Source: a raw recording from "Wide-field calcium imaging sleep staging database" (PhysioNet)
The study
A collection of GCaMP recordings from 12 mice at 16.81 Hz, in 10 s epochs scored as wake, NREM sleep, REM sleep or artefact, for sleep staging from wide-field calcium imaging. The mouse line, the cells expressing GCaMP and the scoring method are not stated here.

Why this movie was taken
It is one minute of one recording of mouse Ms3, one of many, picked to hold a change of state if there was one, not for what it shows; it may be uneventful. The authors scored its 10 s epochs awake, awake, NREM sleep, awake, awake, awake. No stimulus is mentioned. Single panel: the whole dorsal cortex, front apparently up, black outside the brain. Grey reports GCaMP signal change (calcium): mid-grey baseline, white +1.3%, black -1.3%, one contrast throughout. The 504 frames cover 0 to 60 s, about 0.12 s apart, each the mean of 2 and enlarged 4-fold. No scale is recorded. Single cells are not resolved. The whole-brain mean appears to have been removed, so shared slow waves are hidden and regions can look opposed.

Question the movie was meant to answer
Does the spatial or temporal pattern of cortical calcium signal differ between epochs scored as wake and as NREM sleep, and if so, where and when?

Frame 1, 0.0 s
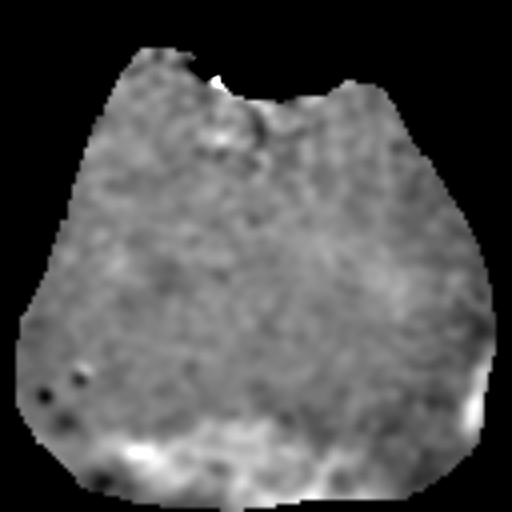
The system is the dorsal cortex of a mouse, both hemispheres seen at once: motor areas at the front, somatosensory cortex behind and lateral to them, retrosplenial cortex along the midline, and visual areas at the back. When neurons fire, calcium enters them and GCaMP brightens, so each point here averages the activity of many cell bodies and processes. Because the expressing cells are not stated, some signal could come from elsewhere than local neuronal spiking. In other work, the waking cortex shows regionally distinct, often bilaterally matched activity tied to movement and sensation, whereas in NREM sleep thalamocortical networks alternate between shared active and silent periods, seen as slow waves. The recording asks whether such a difference appears around the single epoch scored NREM, 20 to 30 s.

The mouse is now in an epoch scored awake, and its cortex is near baseline: most of both hemispheres is weakly mottled, with only a faint rise in lateral parietal or somatosensory cortex of one side. The strong signal lies along the posterior margin and one lateral edge, where large sinuses, blood volume or movement probably contribute. Since the global mean appears removed, this evenness says regions differ little, not that the cortex is silent.

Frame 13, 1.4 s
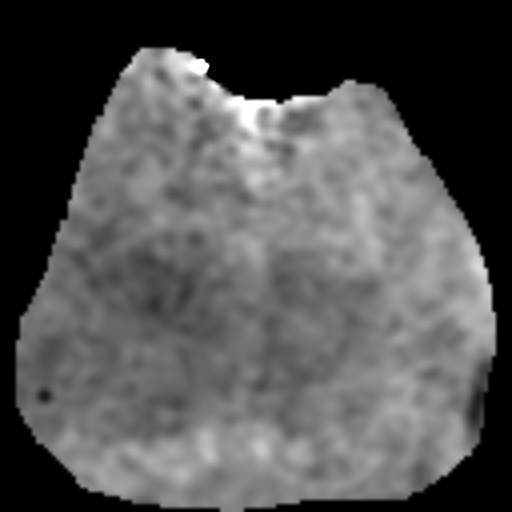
The cortex is moving from near-uniform to regionally patterned activity while the mouse is scored awake. From about 0.7 s, central cortex on both sides of the midline, probably medial somatosensory and parietal areas, falls below baseline, most deeply in one hemisphere. Over the same time, lateral cortex of the other hemisphere rises and a faint ridge along the midline separates the two low zones. The drop builds over several frames, which fits neurons firing less as calcium is cleared and GCaMP slowly dims. With the global mean removed, though, these areas may only be lagging behind a rise elsewhere. The roughly paired layout suggests callosal or shared thalamic drive, but the unequal depth and one-sided lateral rise argue against a purely symmetric event.

The posterior margin signal fades steadily and the lateral edge flips from high to low, while a restless bright patch grows at the frontal midline. Blood flow in large vessels or slight brain movement probably explains much of these edge changes.

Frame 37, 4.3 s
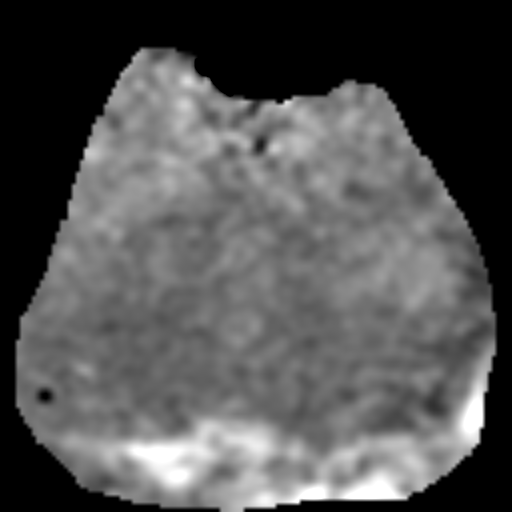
Frontal and posterior cortex take opposite states, then the contrast dissolves while the mouse is still scored awake. The low zone extends back toward visual cortex, deeper in the same hemisphere as before, and lasts until about 3.8 s, still near -0.4% in parietal cortex at 3.6 s. Meanwhile, probable motor and anterior somatosensory cortex rises on one side from about 1.8 s and then as a matched pair by 2.9 s, which fits callosal or shared thalamic drive. Such bilateral frontal activity often accompanies movement in other work, but no behaviour is shown here. The pair fades by 3.3 s, leaving a rise of about 0.4% in lateral somatosensory cortex opposite the deeper dip at 3.6 s; frontal activity therefore ends before the posterior dip does. By 4.3 s central cortex is more even and slightly low.

Between 3.3 and 3.8 s the tissue along the posterior margin brightens abruptly, and the lateral edge then flips from low to high beside fine striping. This speed and edge-hugging shape favour brain movement or sinus blood-volume change, though midbrain activity behind the cortex is possible. With the mean removed, the bright margins could push central cortex down by about 0.1%, so its slight lowness at the end need not mean less firing, whereas the earlier, deeper dip is too large for that.

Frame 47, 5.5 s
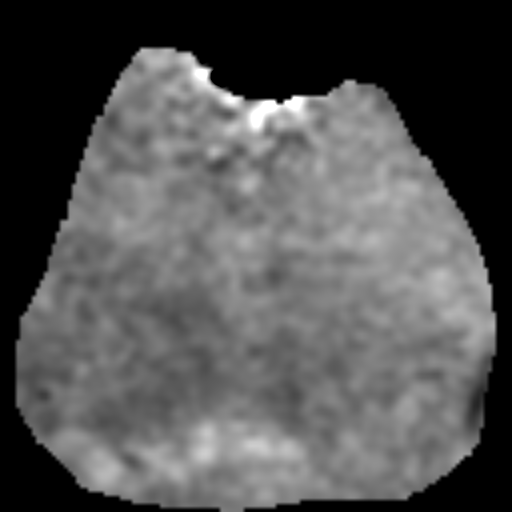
A matched pair of patches in central cortex, probably somatosensory, rises briefly while the mouse is still scored awake. The patches build from about 4.5 s, are clearest at 4.7 s, strongest nearer the midline on one side, and fade by 4.9 s. This pairing away from the margins fits synchronous firing through callosal or shared thalamic input better than an edge movement, though its cause is unknown.

Posterior cortex then falls below baseline on both sides of a faint midline ridge by 5.2 s, again deeper in the hemisphere that dipped earlier, while the opposite lateral cortex stays higher. Because the posterior rim is fading by then, its brightness alone cannot explain this dip, although mean removal still leaves the drop relative.

The lateral edge and nearby posterior rim lose their signal within about 0.6 s, probably as movement or a blood-volume change subsides. The patch behind the cortex at the midline fades more slowly, so midbrain activity remains possible there.

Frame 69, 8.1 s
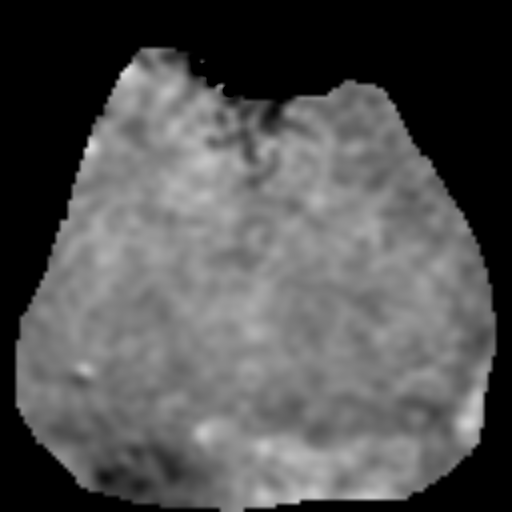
Frontal and posterior cortex again take opposite states, as they did before 2.9 s, while the mouse is scored awake. Posterior cortex, probably visual and parietal, stays low in both hemispheres from 5.5 to 7.6 s, deepest on the same side as before. Probable motor and anterior somatosensory cortex rises around 6.0 to 6.3 s, weakens, then forms a broad paired band at 7.6 s. This recurring pairing suggests shared callosal or thalamic drive, although mean removal can exaggerate the opposition.

Between 7.6 and 8.1 s the contrast collapses and posterior cortex returns close to baseline, leaving a weak frontal rise, mainly on one side. The lateral edge flips from low to high and one side of the posterior rim darkens, so slight brain movement or a blood-volume change probably accompanies the collapse, as around 3.8 s. A thin oblique line at 6.8 to 7.3 s and branching dark lines at the frontal midline look like vessels, supporting that reading rather than local firing.

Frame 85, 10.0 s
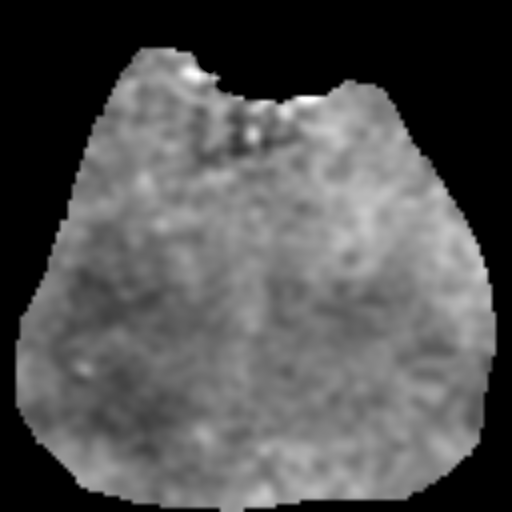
The cortex rebuilds its front-to-back opposition from a near-even state, with the mouse still scored awake. Regional differences stay weak from 8.5 to 8.7 s. Then central cortex of one hemisphere, probably somatosensory and parietal, falls below baseline at 9.1 s. By 9.7 s the low zone reaches lateral and posterior cortex, while the other hemisphere shows a shallower dip across the midline ridge. Frontal cortex rises on both sides at 9.7 s, but by 10.0 s the rise persists mainly in frontal and lateral cortex opposite the deeper dip.

The posterior rim has already quieted by 8.5 s, so this dip does not need a bright rim to drive it through mean removal. Less firing, with GCaMP dimming as calcium clears, fits the build-up over about a second. A slow rise in blood volume absorbing light could look similar. The tissue at the frontal midline keeps flickering in fine vessel-like patterns, probably from blood flow or movement, separate from the broader cortical change.

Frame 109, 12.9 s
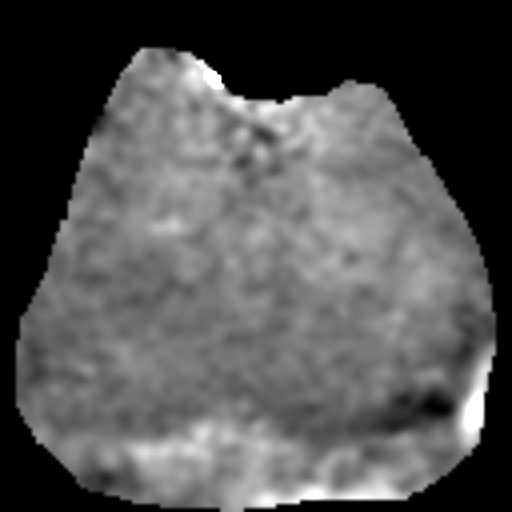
The cortex goes through the same sequence a third time, now in the second epoch scored awake: front-to-back opposition builds, then gives way to an abrupt change at the edges. The low zone shrinks from 10.5 s and regions are nearly even by 11.5 s. Central cortex of the usual hemisphere dips again at 11.9 s. By 12.4 s paired patches rise in probable motor and anterior somatosensory cortex, stronger opposite the deeper dip, while posterior cortex is low on both sides.

By 12.9 s this contrast has weakened, and the posterior rim and lateral edge have brightened beside a dark band. Such a bright-dark pair favours brain displacement or a sinus volume change over firing. The same order ended near 3.8 and 8.1 s, so frontal activation may accompany an intermittent movement that shifts the brain, though no behaviour is shown.

The frontal midline darkens sharply at 10.5 s, then recovers without a matching cortical change, probably vascular.

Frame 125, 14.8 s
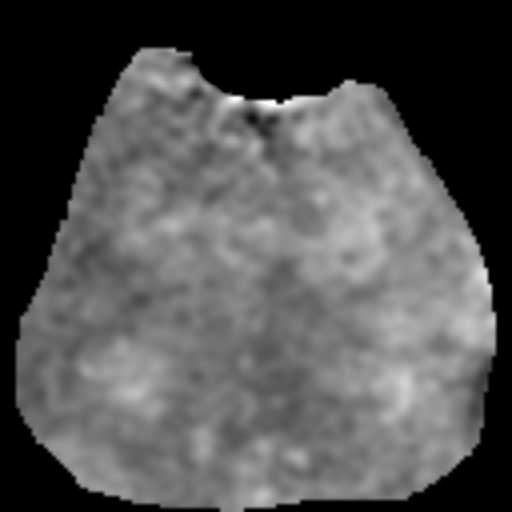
Posterior cortex breaks briefly out of its usual low state with a matched pair of rises, with the mouse still scored awake. At 13.8 s a faint frontal pair, probably motor and anterior somatosensory cortex, is up again. By 14.2 s posterior cortex is low, deeper in the usual hemisphere, beside a midline ridge. A faint visual rise at 14.4 s vanishes again, and visual cortex of the usual hemisphere is low at 14.7 s. Patches of about 0.2% then appear in probable visual cortex of both hemispheres in a single step at 14.8 s, while medial cortex, probably including retrosplenial areas, stays low at about -0.2% and the midline ridge is lost.

Mirror-image patches away from the margins fit neurons firing together through shared thalamic or callosal input. Their onset within about 0.12 s suits a short synchronous burst better than a blood-volume change, which is slower. Visual input or a spontaneous event could drive them; neither can be identified here. Visual and medial areas thus separate, so posterior cortex does not act as one fixed counterpart to frontal cortex.

The strong edge signal persists at 13.2 s but is largely gone by 13.5 s, over a second before the patches, so displacement there is an unlikely cause.

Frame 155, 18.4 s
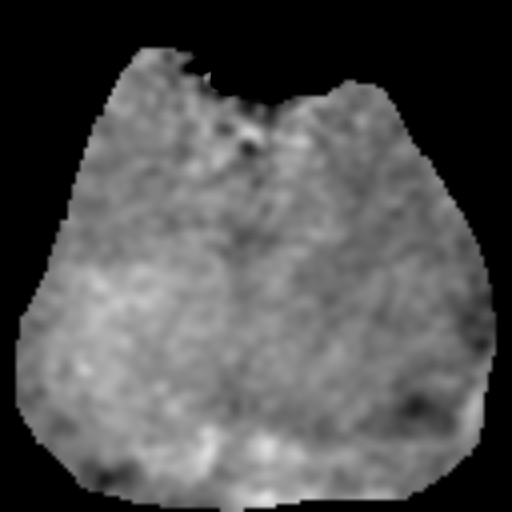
Visual cortex fires in two further paired bursts, and the second is followed by a wave of activity ahead of it, with the mouse still scored awake. The 14.8 s pair is gone by about 15 s, and medial posterior cortex stays slightly low until 16.6 s. Visual patches rise by about 0.26% on both sides at 16.5 s and are gone by 16.6 s. Front-to-back opposition then returns at 17.1 to 17.2 s: probable motor and anterior somatosensory cortex rises as paired oblique bands while posterior cortex falls, deeper in the usual hemisphere.

Within a quarter of a second this reverses. Visual cortex of both hemispheres rises from 17.3 s and peaks at 17.4 s, about 0.7% in the usually lower hemisphere and 0.3% in the other, while frontal cortex loses its rise. Somatosensory cortex of the stronger hemisphere rises next, by 17.6 s, and that hemisphere stays broadly raised to 18.4 s without an equal rise opposite. Activity may thus spread forward from visual cortex through cortico-cortical connections. Voltage imaging has seen slow waves running from visual to motor cortex, more often as mice near waking from anaesthesia (PMC5401891). Separate areas rising in turn would look similar.

The lateral edge and posterior rim flare at 18.1 to 18.4 s, with a dark spot in posterolateral cortex opposite the rise. Movement or blood volume could therefore exaggerate the late asymmetry, but not the visual burst almost a second earlier.

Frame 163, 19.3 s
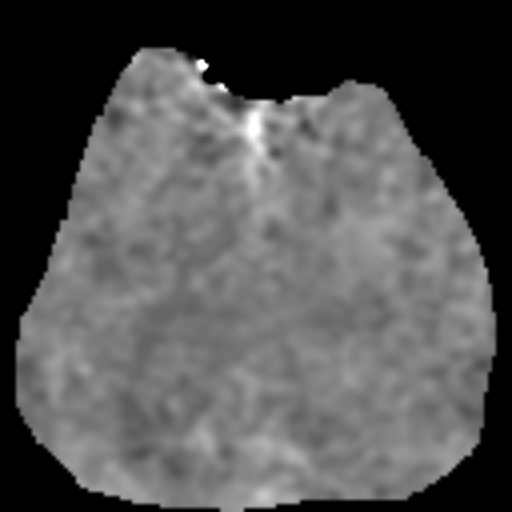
The cortex loses its one-sided activity and returns to near-uniform signal, less than a second before the epoch scored NREM begins. The somatosensory-to-visual rise in the usually lower hemisphere weakens by 18.7 s and is only a faint lateral remnant by 18.8 s. The posterior rim and the dark posterolateral spot opposite fade over the same time, so movement or blood volume probably did exaggerate the asymmetry; the remnant fits GCaMP dimming as firing subsides. A very weak pair in probable anterior somatosensory cortex at 19.0 s is barely above the mottling and does not last.

Along the frontal midline, a narrow bright line sharpens from 19.0 s and is strong by 19.2 to 19.3 s, with short side branches. This resembles the midline sinus and its tributaries, so less light-absorbing blood or a slight displacement is likelier than firing.

Nothing here clearly announces sleep, but with the global mean removed, even signal could hide a change shared by the whole cortex.

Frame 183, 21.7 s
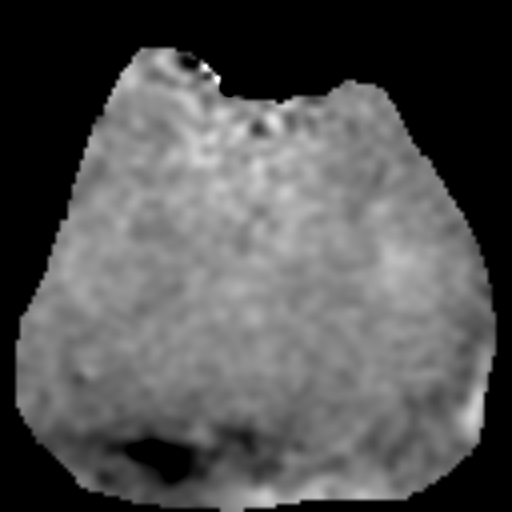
The cortex enters the epoch scored NREM with a pattern already seen in waking, which then narrows to one somatosensory area. By 19.7 s, just before the boundary, a pair of patches rises in probable motor and anterior somatosensory cortex while cortex behind them falls on both sides of the midline. After 20 s the opposition becomes one-sided: the anterior rise condenses in one hemisphere and shifts back and sideways into lateral somatosensory cortex, reaching about 0.5% at 21.0 s, then weakens. The low zone of the other hemisphere moves from somatosensory toward posterolateral, probably visual, cortex by 20.5 to 20.9 s, then fades. Local spread of firing, whisker or limb input, or areas rising and quieting in turn could produce this. A travelling slow wave is possible too, but the waking epochs showed similar dips.

At 21.5 s the posterior rim and lateral edge flare, and by 21.7 s the posterior margin has turned dark on one side. That abruptness favours brain displacement or a blood-volume change. The brief central and frontal rise at 21.7 s reaches about 0.4% in motor cortex, whereas the dark margin could lift the rest by only a few hundredths of a per cent through mean removal, so displacement or firing must supply most of it. The frontal midline line turns into dark branches by 20.5 to 21.4 s, supporting a vascular origin.

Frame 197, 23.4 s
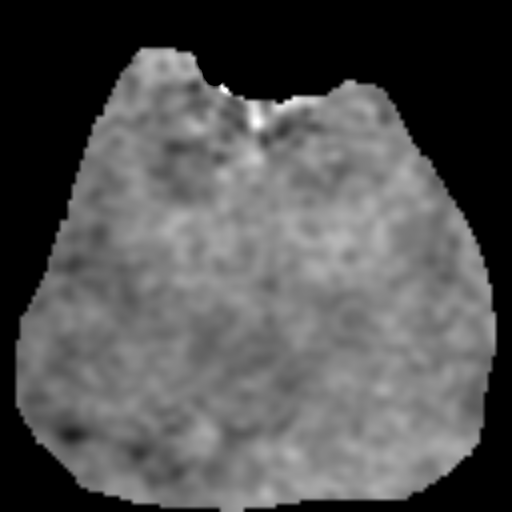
The cortex, now within the epoch scored NREM, keeps weak, changing regional contrast rather than one sustained sleep-like pattern, until visual cortex bursts again on both sides. The posterior margin recovers only partly by 22 s and stays dark on one side, whereas the central rise goes with the sharpest part of the edge event, which fits displacement better than mean removal.

By 22.3 to 22.5 s lateral, probably somatosensory, cortex is slightly raised on both sides, stronger in one hemisphere, while posterior cortex is low beside a faint midline ridge. A more central pair in motor and anterior somatosensory cortex rises at 23.0 to 23.1 s. At 23.3 s paired patches of about 0.2% then appear in probable visual cortex and are nearly gone by 23.4 s, as probable frontal motor patches dip in both hemispheres, just ahead of the still raised central zone. Frontal and somatosensory areas, which often rose together in waking, thus briefly separate. A short volley shared through callosal or thalamic input fits the visual pair, which looks like those in the preceding waking epoch. Local silencing could explain the frontal dip, but it is small, and the midline vessel signal flares at 22.8 and 23.4 s. Any slow wave shared by the whole cortex would remain hidden.

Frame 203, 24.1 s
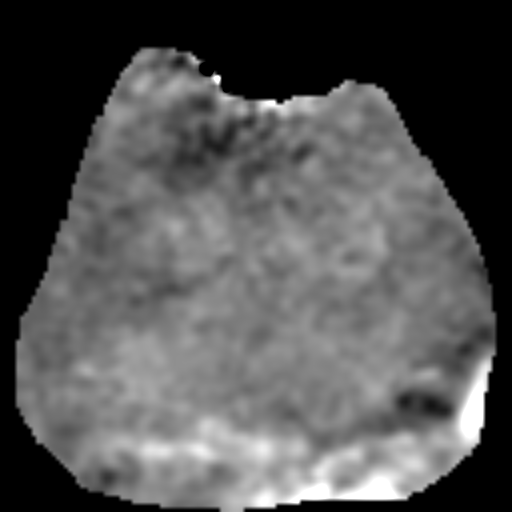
Posterior cortex, probably visual, rises twice more within half a second while the mouse is in the epoch scored NREM, completing a run of three bursts about 0.35 s apart that began at 23.3 s. Paired patches of about 0.26% appear at 23.6 s, fade almost to baseline by 23.9 s, then return at 24.0 s more strongly in the usually lower hemisphere. This spacing, near 3 per second, lies in the delta range of NREM slow waves, so rhythmic thalamocortical drive is plausible; but the similar waking pairs show that such bursts are not unique to scored sleep, and three are too few to establish a rhythm. Probable frontal motor cortex stays near or below baseline, mostly low on one side, and darkens by 24.1 s, but ragged vessel-like patterns there make blood volume or displacement as likely as reduced firing.

Between 24.0 and 24.1 s the posterior rim and one lateral edge brighten abruptly beside a dark band, too suddenly for a gradual cortical spread and probably from brain movement. Like the event at 18.3 s, and unlike the earlier ones, this one follows a visual rise rather than frontal activation, weakening my suggestion that frontal activation accompanies such movement. A brief arousal is possible but not shown.

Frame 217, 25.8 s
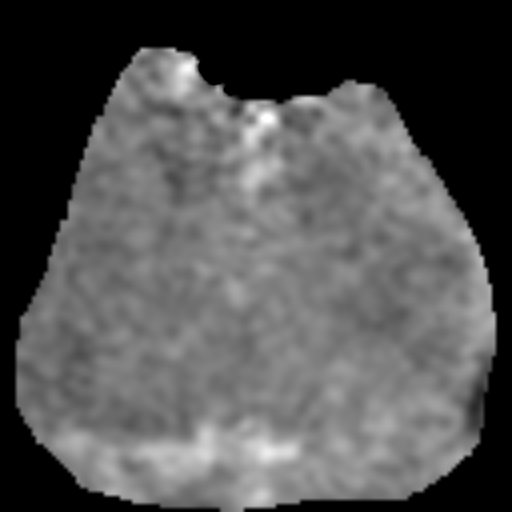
Frontal and anterior somatosensory cortex falls on both sides, reversing the usual front-to-back opposition within the epoch scored NREM. The ragged dark patch over probable motor cortex mostly disappears by 24.3 s, leaving a dark branching line at the midline; that quick change of form favours vessels or displacement over local silencing at 24.1 s. By 24.7 s a softer low zone lies on both sides of the midline further back, probably medial motor cortex, while parietal cortex is slightly raised. The dip then deepens in anterior somatosensory cortex, to about -0.3% in both hemispheres at 25.2 to 25.3 s, and fades toward baseline by 25.8 s. Its matched, gradual build-up over about half a second fits less firing through shared input. Blood volume could contribute, since the midline vessel signal flips from dark to bright between 24.9 and 25.2 s.

The lateral edge fades by 24.9 s, then it and the posterior rim flare again at 25.3 s, as the dip is deepest. The bright margins could lower central cortex by about 0.1% through mean removal, so they explain only part of the dip, which had begun before this second flare. Tissue behind the cortex stays bright near the midline, so midbrain activity or sinus blood volume may contribute there. Cortex is nearly even by 25.8 s, with no sustained regional sign of sleep.

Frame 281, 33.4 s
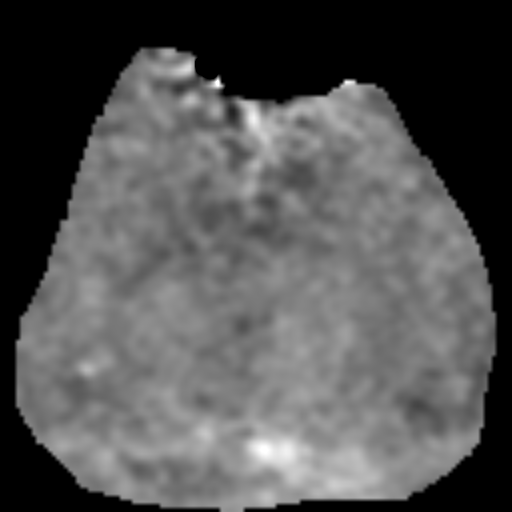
Visual cortex first falls into a long, uneven low state in one hemisphere late in the NREM epoch, then bursts upward on both sides after the scored return to wake. Another brief visual pair appears at 26.4 s. Anterior somatosensory and central cortex is low on both sides near 27.2 s, while visual cortex of the usual hemisphere is mostly low from about 26.5 to 30.4 s, averaging near -0.3% from 28 s and twice reaching -0.4%, with brief returns toward baseline. Such repeated dips suit intermittent reductions of firing, as in local slow waves, better than one long silence; light-absorbing blood is an alternative. The bright posterior rim and an edge flare at 28.5 s could lower cortex by only about 0.1% through mean removal. The low state does not end at the scored boundary: it lifts near 30.7 to 31.1 s, then returns to -0.4% by 31.8 to 32.0 s.

From 33.0 to 33.2 s visual and parietal cortex rises on both sides, to about 0.5% in the usually lower hemisphere and 0.3% in the other, as frontal cortex falls to about -0.3%; this fades at 33.4 s. It reverses the common waking opposition. In other mesoscale calcium imaging, NREM alternates between such an occipital-high, sensorimotor-low pattern and its opposite, and waking resembles it mainly when the mouse is drowsy (PMC9653484). The cortex may therefore still be drowsy here, which no behaviour in the movie confirms.

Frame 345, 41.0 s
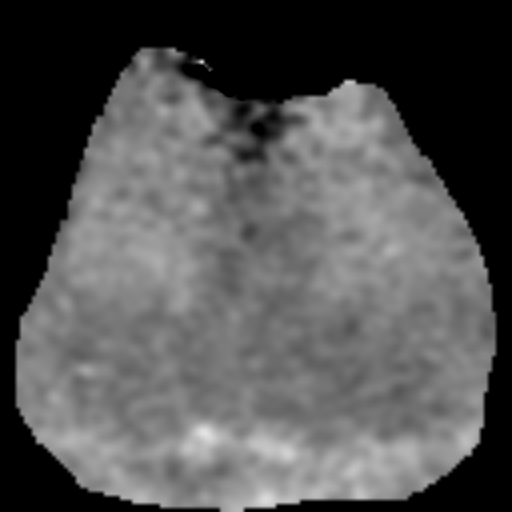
Posterior cortex of both hemispheres rises above frontal cortex in repeated bursts, the strongest reversal of the waking opposition so far, although the mouse is scored awake. Visual and parietal cortex peaks at 33.6 s, about 0.6% in one hemisphere and 0.35% in the other, with anterior somatosensory and motor cortex at -0.3% or lower and a low strip along the midline. Weaker peaks follow near 34.1, 34.5 and 35.2 s, the activity shifting toward medial, probably parietal and retrosplenial, cortex. Posterolateral cortex of one hemisphere falls to about -0.3% from 34.2 to 34.9 s while its counterpart stays raised. No edge flare accompanies the bursts, so displacement is an unlikely cause. Synchronous firing through thalamic or callosal input fits better. This is the occipital-high pattern that others found alternating with its opposite in NREM, and in drowsy waking (PMC9653484); drowsiness outlasting the scored NREM epoch is my best guess, with quiet wakefulness or visual input as alternatives.

The posterior rise is gone by 35.7 s. Somatosensory to visual cortex of the usual hemisphere then falls to about -0.3% near 36.6 to 37.4 s, with a weaker counterpart; the bright rim could account for about a third of this through mean removal. Cortex is nearly even at 38.5 s. From 39.2 to 40 s a pair rises in probable motor and anterior somatosensory cortex, slightly stronger in one hemisphere, restoring the familiar waking opposition by 41.0 s. The frontal midline turns into a dark branching patch, so displacement or blood volume may contribute to the medial low strip behind it.

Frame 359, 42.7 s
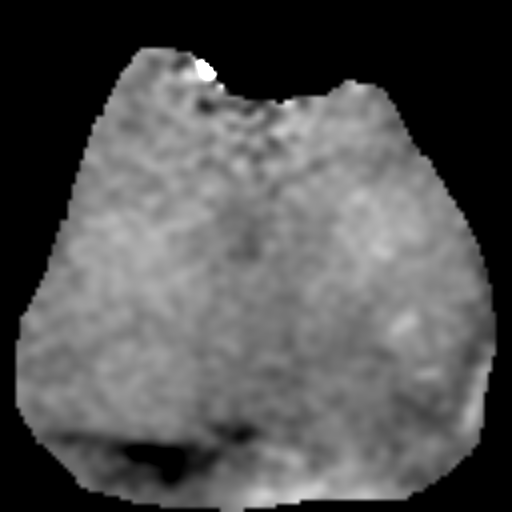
The waking cortex holds a matched lateral activation while medial frontal cortex stays relatively low. Probable somatosensory cortex, still weakly raised at 41.3 s, strengthens on both sides by 41.6 to 41.9 s and persists to 42.7 s. Between the pair, probable medial motor cortex is low from 41.3 to 42.1 s, then recovers to a small midline remnant. Lateral and medial areas thus separate in waking too, weakening the similar split at 23.4 s as a sleep sign. Shared thalamic or callosal drive could sustain the pair, though its cause is not shown.

The posterior margin darkens on one side by 41.3 s, nearly recovers at 42.1 s, then darkens more deeply at 42.7 s. The opposite lateral edge flares in step, at 41.2 s and again from 42.6 s, and returns close to baseline between. Repeated brain displacement or sinus blood volume fits, as at 21.7 s. Visual cortex beside that margin rises as it darkens; mean removal alone would lift both hemispheres, so displacement or local firing may contribute.

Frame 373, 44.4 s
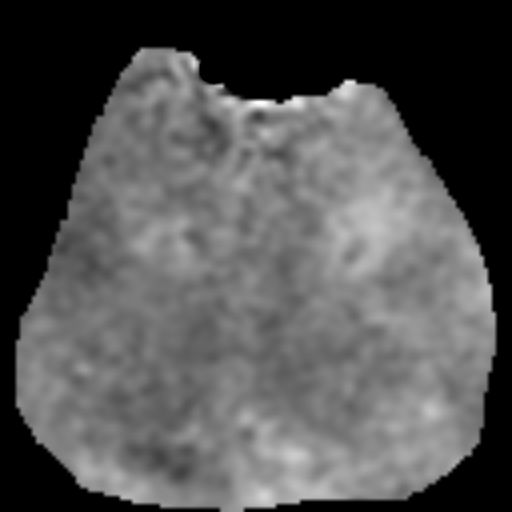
The cortex replaces its broad lateral activation with a smaller, more medial pair as the edge disturbance subsides, with the mouse still scored awake. Lateral, probably somatosensory, cortex stays raised on both sides until about 43.3 s, while medial motor cortex dips again, most broadly at 43.5 s. The lateral rise then weakens. By 44.1 to 44.4 s, patches nearer the midline, probably anterior somatosensory or adjoining motor cortex, are raised in both hemispheres, stronger in one. Cortex lateral to the weaker patch falls, and posterior cortex is mildly low on both sides, so the familiar waking opposition returns. Shared callosal or thalamic drive shifting between body-map areas could explain this.

The posterior margin and opposite lateral edge peak together at 42.9 s and largely recover by 43.5 s, favouring one brief brain displacement. Visual cortex beside that margin loses its rise over the same time, so mean removal or displacement probably contributed. Here the medial pair follows the edge event, further weakening the idea that frontal activation reliably precedes movement.

